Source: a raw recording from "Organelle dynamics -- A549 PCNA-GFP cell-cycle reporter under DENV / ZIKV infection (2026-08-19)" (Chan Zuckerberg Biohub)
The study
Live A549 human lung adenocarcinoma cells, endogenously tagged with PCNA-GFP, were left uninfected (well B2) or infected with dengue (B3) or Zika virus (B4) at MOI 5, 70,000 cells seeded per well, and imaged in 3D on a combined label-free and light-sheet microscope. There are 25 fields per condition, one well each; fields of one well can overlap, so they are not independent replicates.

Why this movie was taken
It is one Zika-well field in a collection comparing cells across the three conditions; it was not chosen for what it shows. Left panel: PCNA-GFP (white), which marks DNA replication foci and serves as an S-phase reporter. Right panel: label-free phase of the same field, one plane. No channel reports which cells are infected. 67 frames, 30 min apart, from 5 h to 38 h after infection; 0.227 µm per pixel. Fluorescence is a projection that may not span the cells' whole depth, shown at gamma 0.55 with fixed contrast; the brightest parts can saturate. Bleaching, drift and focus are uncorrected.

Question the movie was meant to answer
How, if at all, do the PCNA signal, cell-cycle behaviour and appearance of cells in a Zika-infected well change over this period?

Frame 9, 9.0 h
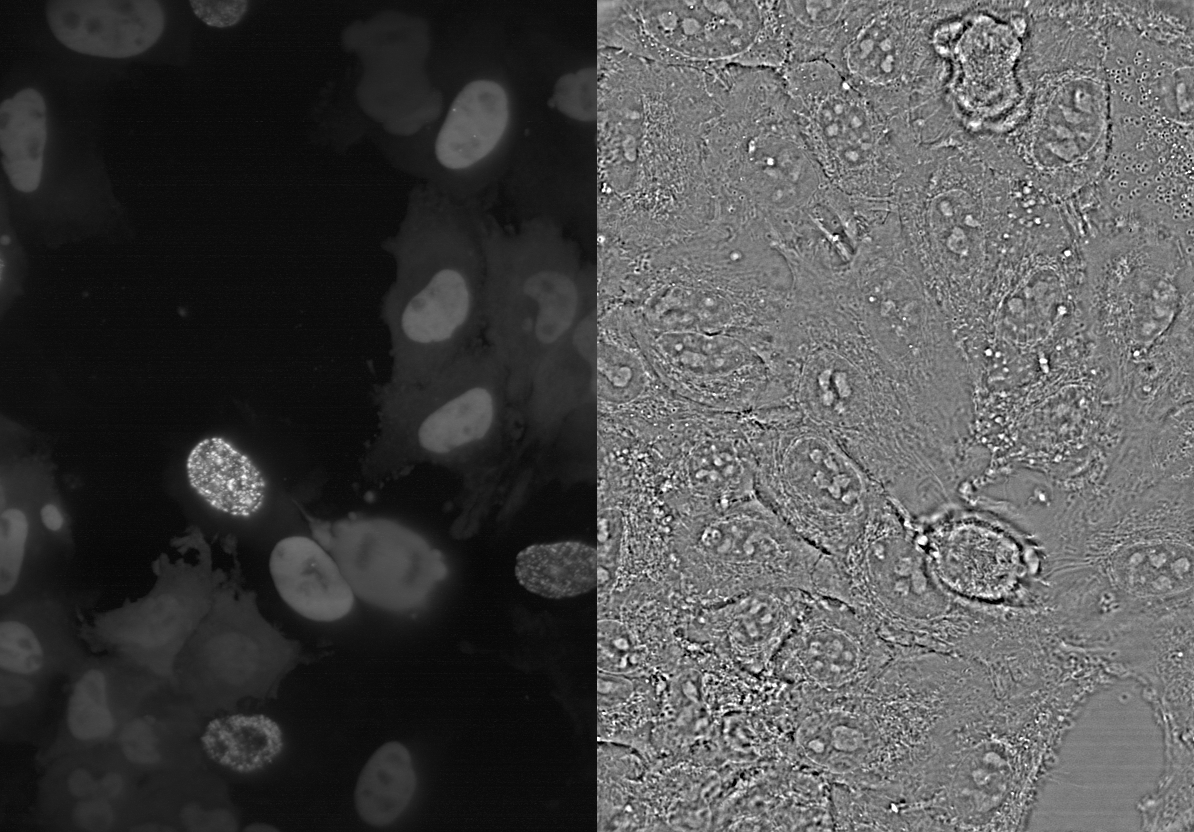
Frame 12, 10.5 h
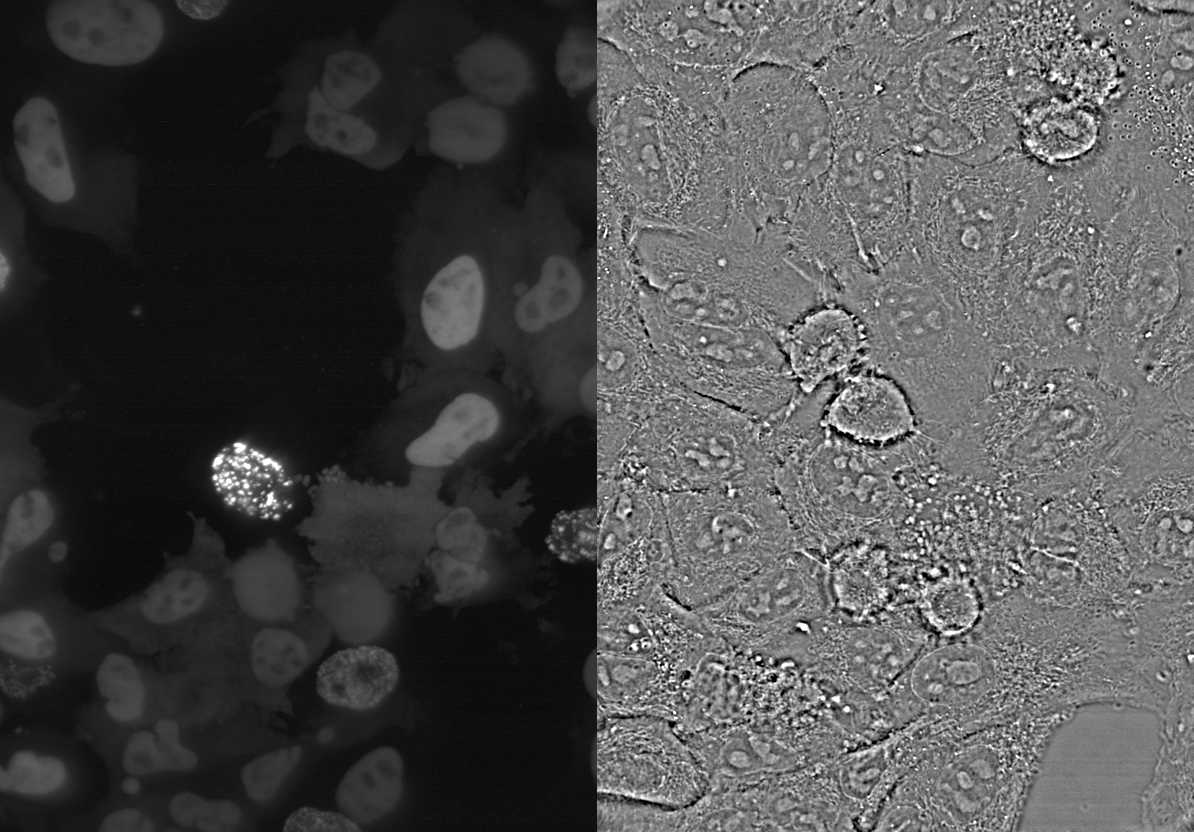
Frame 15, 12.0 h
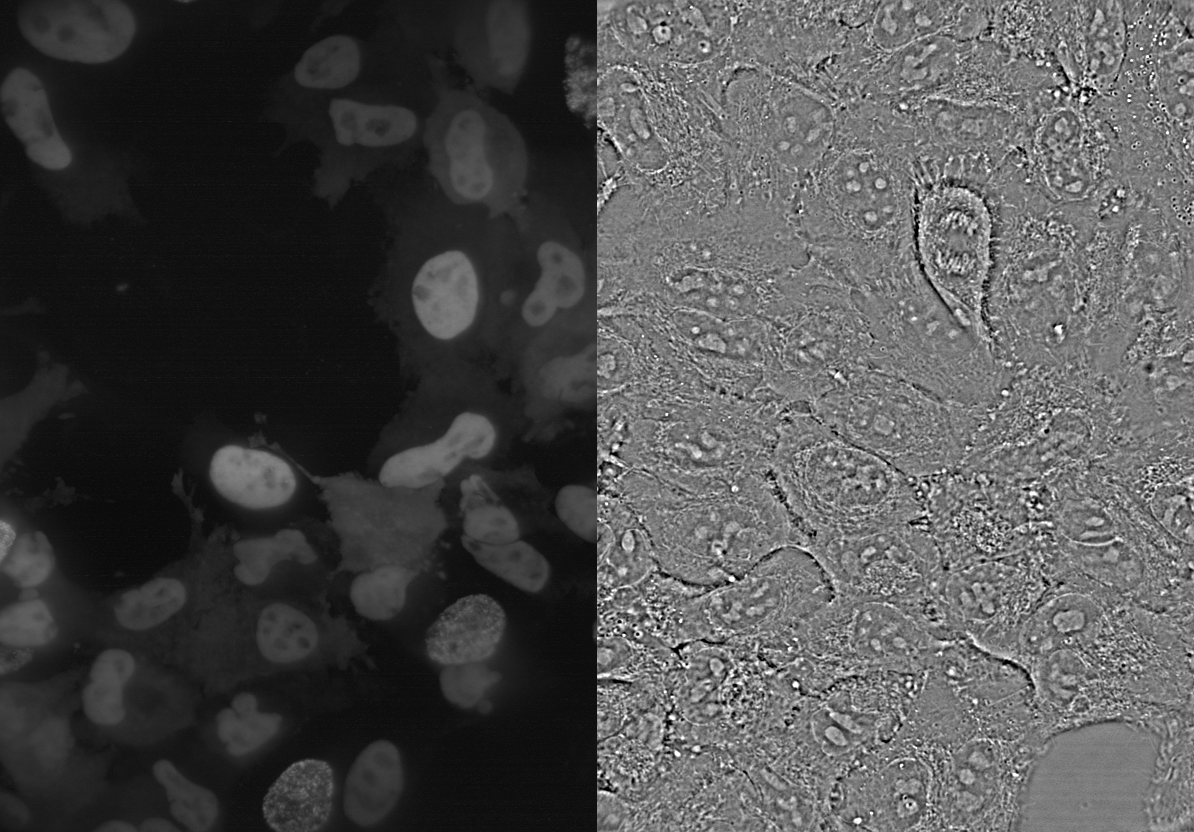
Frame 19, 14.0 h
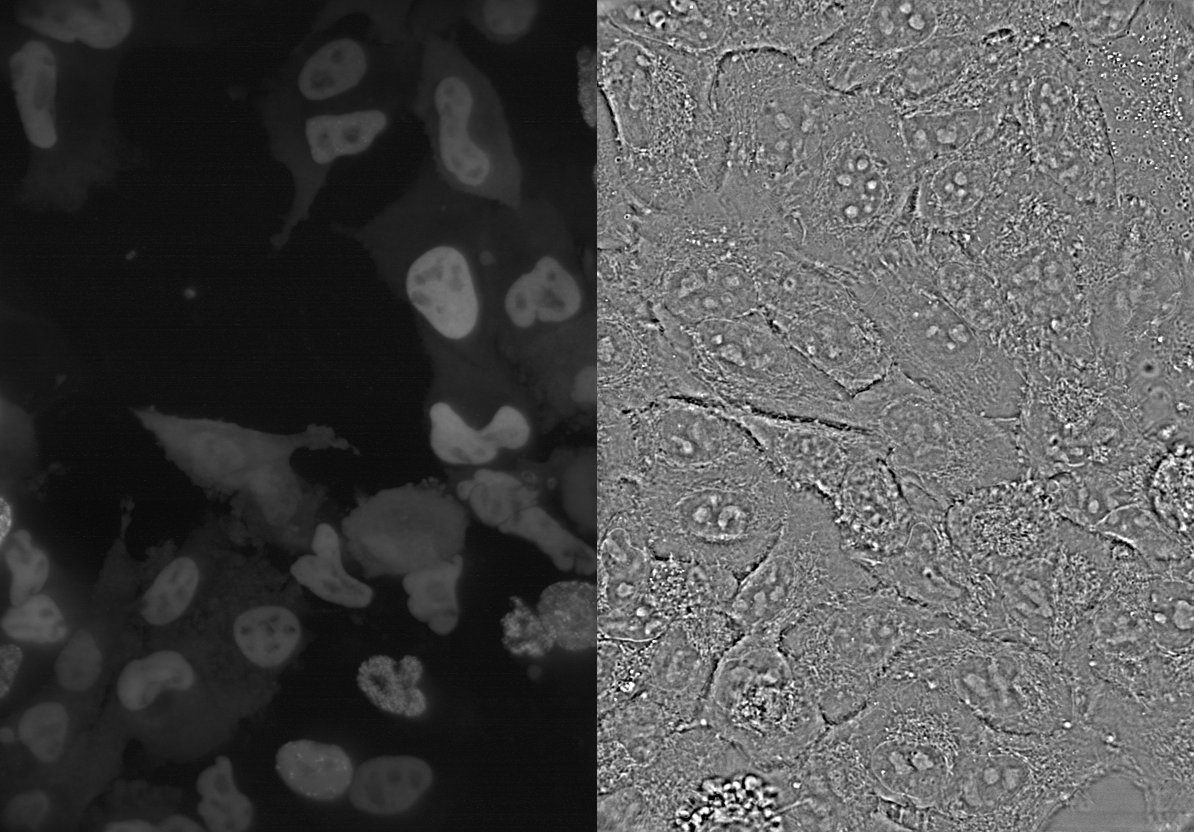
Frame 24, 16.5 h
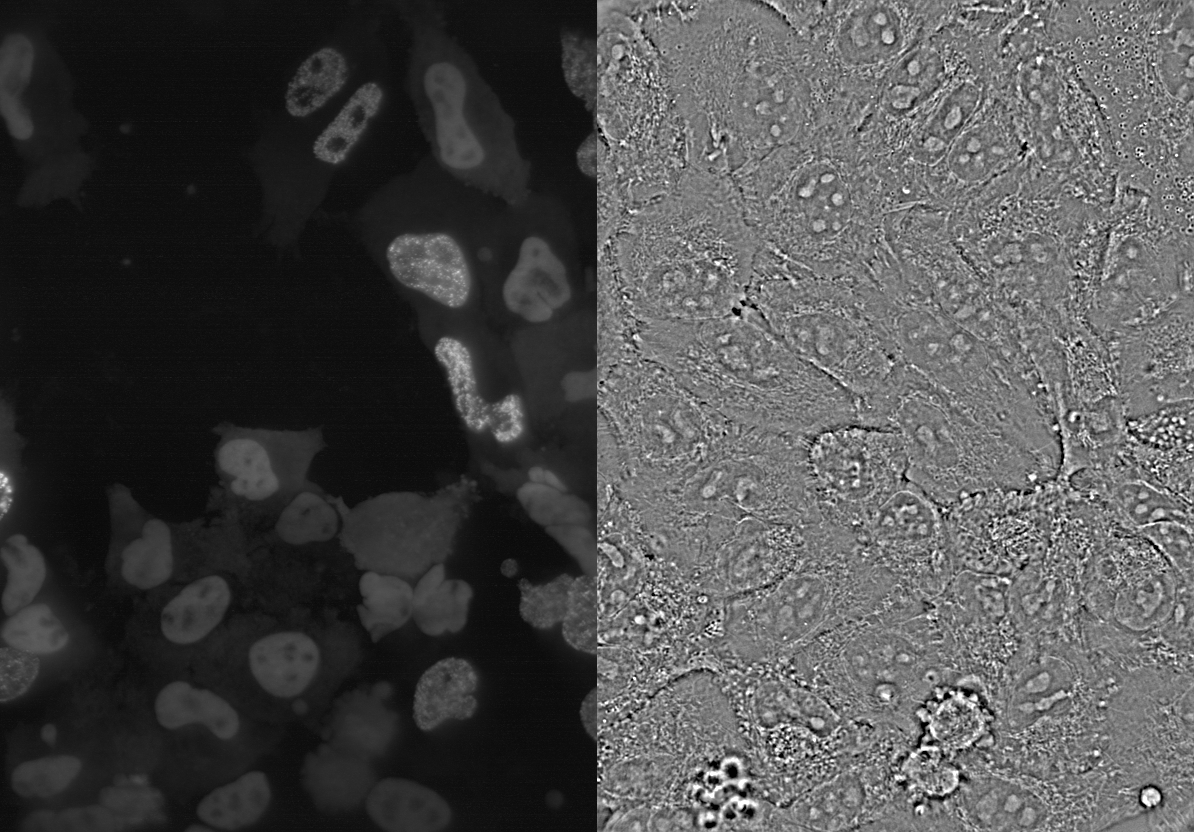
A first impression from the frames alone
A probable nucleus-free cytoplast persists about 11 h, then blebs, rounds, re-extends and contracts again as neighbours begin to die. Seen: after the 9-9.5 h division a spread sheet holds even PCNA with no nucleus in either channel. It stays spread and changes shape until 20.5 h, blebs over its whole surface at 21 h, is a ball at 21.5 h, a pointed spindle at 22.5-23.5 h, and a refractile body by about 25 h. Known: cytoplasts lacking a nucleus can adhere, move and carry out cytoplasmic apoptosis steps. Inference: the death-like contraction seen in nucleated cells here can run without a nucleus and without new transcription in that compartment, and is at first reversible. If the parent cell was infected, the fragment could also carry cytoplasmic RNA virus replication, making it a natural test of whether the virus needs a nucleus to trigger collapse.

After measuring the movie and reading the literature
Apparently nucleus-free cell fragment lasts 11 hours, then contracts
In one Zika-well film, one dividing human lung cell seems to leave both new nuclei on one side and a large sheet with no visible nucleus on the other; the sheet stays spread for about 11 hours, then blebs, rounds up and stays contracted, but whether it died, was infected, or behaved so because of the virus was not tested.

The deciding tests could not be run: there is no DNA label, full stack, membrane marker, infection marker or caspase signal. What follows is one fragment, seen once in six fields.

A cell near the centre is in anaphase at 9.0 h, with two dark chromosome plates in even PCNA. By 10.0 h both new nuclei lie on the right and the left side is a broad sheet with none visible. How that happened falls between frames.

From 13.5 to 20.5 h the sheet's smoothed PCNA peaks at 1.13-1.41 of its median without a nuclear edge; a neighbour 1-1.5 h after division has 3.6-4.8 times more PCNA in its nucleus than in its cytoplasm. Frame 13 was less even (2.27), and most other control circles were not confirmed on target. Phase shows nucleoli and rims next door but only a granular cluster in the sheet. One uninfected division restores visible nuclei within an hour. Even PCNA alone would not suffice, as one Zika-well cell has nucleus-like bodies lacking it. Sheet plus sister nuclei exceed the parent's PCNA by 15-31%, so the budget closes only roughly.

The sheet covers 390-530 µm² until 20.5 h, blebs at 21.0 h, and is a 216 µm² ball at 21.5 h. PCNA before and after, 412k and 465k, supports one body, though totals range from 386k to 561k. It then becomes pointed, later compact and refractile, at 173-204 µm² until it leaves near 27.5 h. Area never recovers, so 're-extends' and reversibility are not supported. PCNA is kept; death is not shown.

Could the processing create this? A projection of limited depth and a single phase plane could hide a nucleus, and display gamma and overlap distort totals. They would not create the blebs or ball, which appear in both channels, and no target pixel was saturated. Drift does not explain the shape changes.

One daughter in a dengue field is a possible second case: no clear nucleus for about 7 h, then blebs and a spiky body; its sister, with faint nucleoli, blebs about 2 h later. None was noticed in two uninfected and two Zika fields, from sampled frames, so absence is not shown.

The safest reading is a probable cytoplast from a faulty division that blebbed and contracted. The nearest paper opened shows abnormal mitosis and progeny death under Zika (PMC5180086); what remains new is one fragment followed from birth. That viral collapse needs no nucleus is untested.

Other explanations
1. Hidden nucleus that does not import PCNA, or lies outside the projected depth (0.13). For: 1 cell in B4_0107, frames 57-64, has PCNA even or low over two nucleus-like bodies in phase. Against: no such body in this sheet's phase plane and two sister nuclei already accounted for.
2. Blebbing body is another cell (0.05). Against: sole candidate, similar integrated PCNA.
3. Sheet stayed an arm of a daughter, wholly or for the first hours (0.1). For: no membrane marker. Against: sisters drew away to the right while it stayed. The sisters were near the field edge by about frames 27-28 and were not followed, so they cannot be compared at the time of blebbing.
4. Detachment or crowding with no death programme (0.4). For: PCNA kept, tethered pointed shape. Against: whole-surface blebbing also seen in 2 nucleated cells in B4_0107; that likeness is by eye.
5. Ordinary limited lifetime of any cytoplast, unrelated to Zika: not excluded; 0 uninfected cytoplasts available.

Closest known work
Nearest opened: PMC5180086 (passages). Zika-infected neural progenitors with histone label show lagging chromosomes, micronuclei, multipolar spindles and progeny death. Same: faulty divisions and later death in a Zika culture. Differs: passages read describe no nucleus-free daughter; other cell type. Left as new: a single probable cytoplast followed from birth at division to contraction in a Zika well.
PMC7500557 (opened, a check, the passage only described preparation and staining): deliberately enucleated cells used for mechanics.
PMC12341899 (abstract opening only): locomotion of enucleated cells. PMC5303270 (abstract opening only): Zika, centriolar foci and spindle positioning. PMC5438690 (abstract opening only): binucleated cells from unsuccessful mitosis.
Apoptosis-like steps in cytoplasts are recalled from older work, which my search did not find; this is a lead and was not read.

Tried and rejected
Even PCNA as sole proof of no nucleus: rejected, since 1 B4_0107 cell has nucleus-like bodies without PCNA and normal daughters look nucleus-free in one frame. Watershed core max/median: up to 1.94, contaminated by neighbours, replaced by hand regions. Six of eight control circle pairs: not confirmed on target, unused, two inverted. Drift by phase correlation: failed early. B4_0091 candidate: has a crescent nucleus. B4_0107 frame 22 pair: nuclei return at frame 23. Re-spreading after the ball: contradicted by area. My earlier statement that the sister nuclei did not bleb with the sheet: withdrawn, they were not followed.

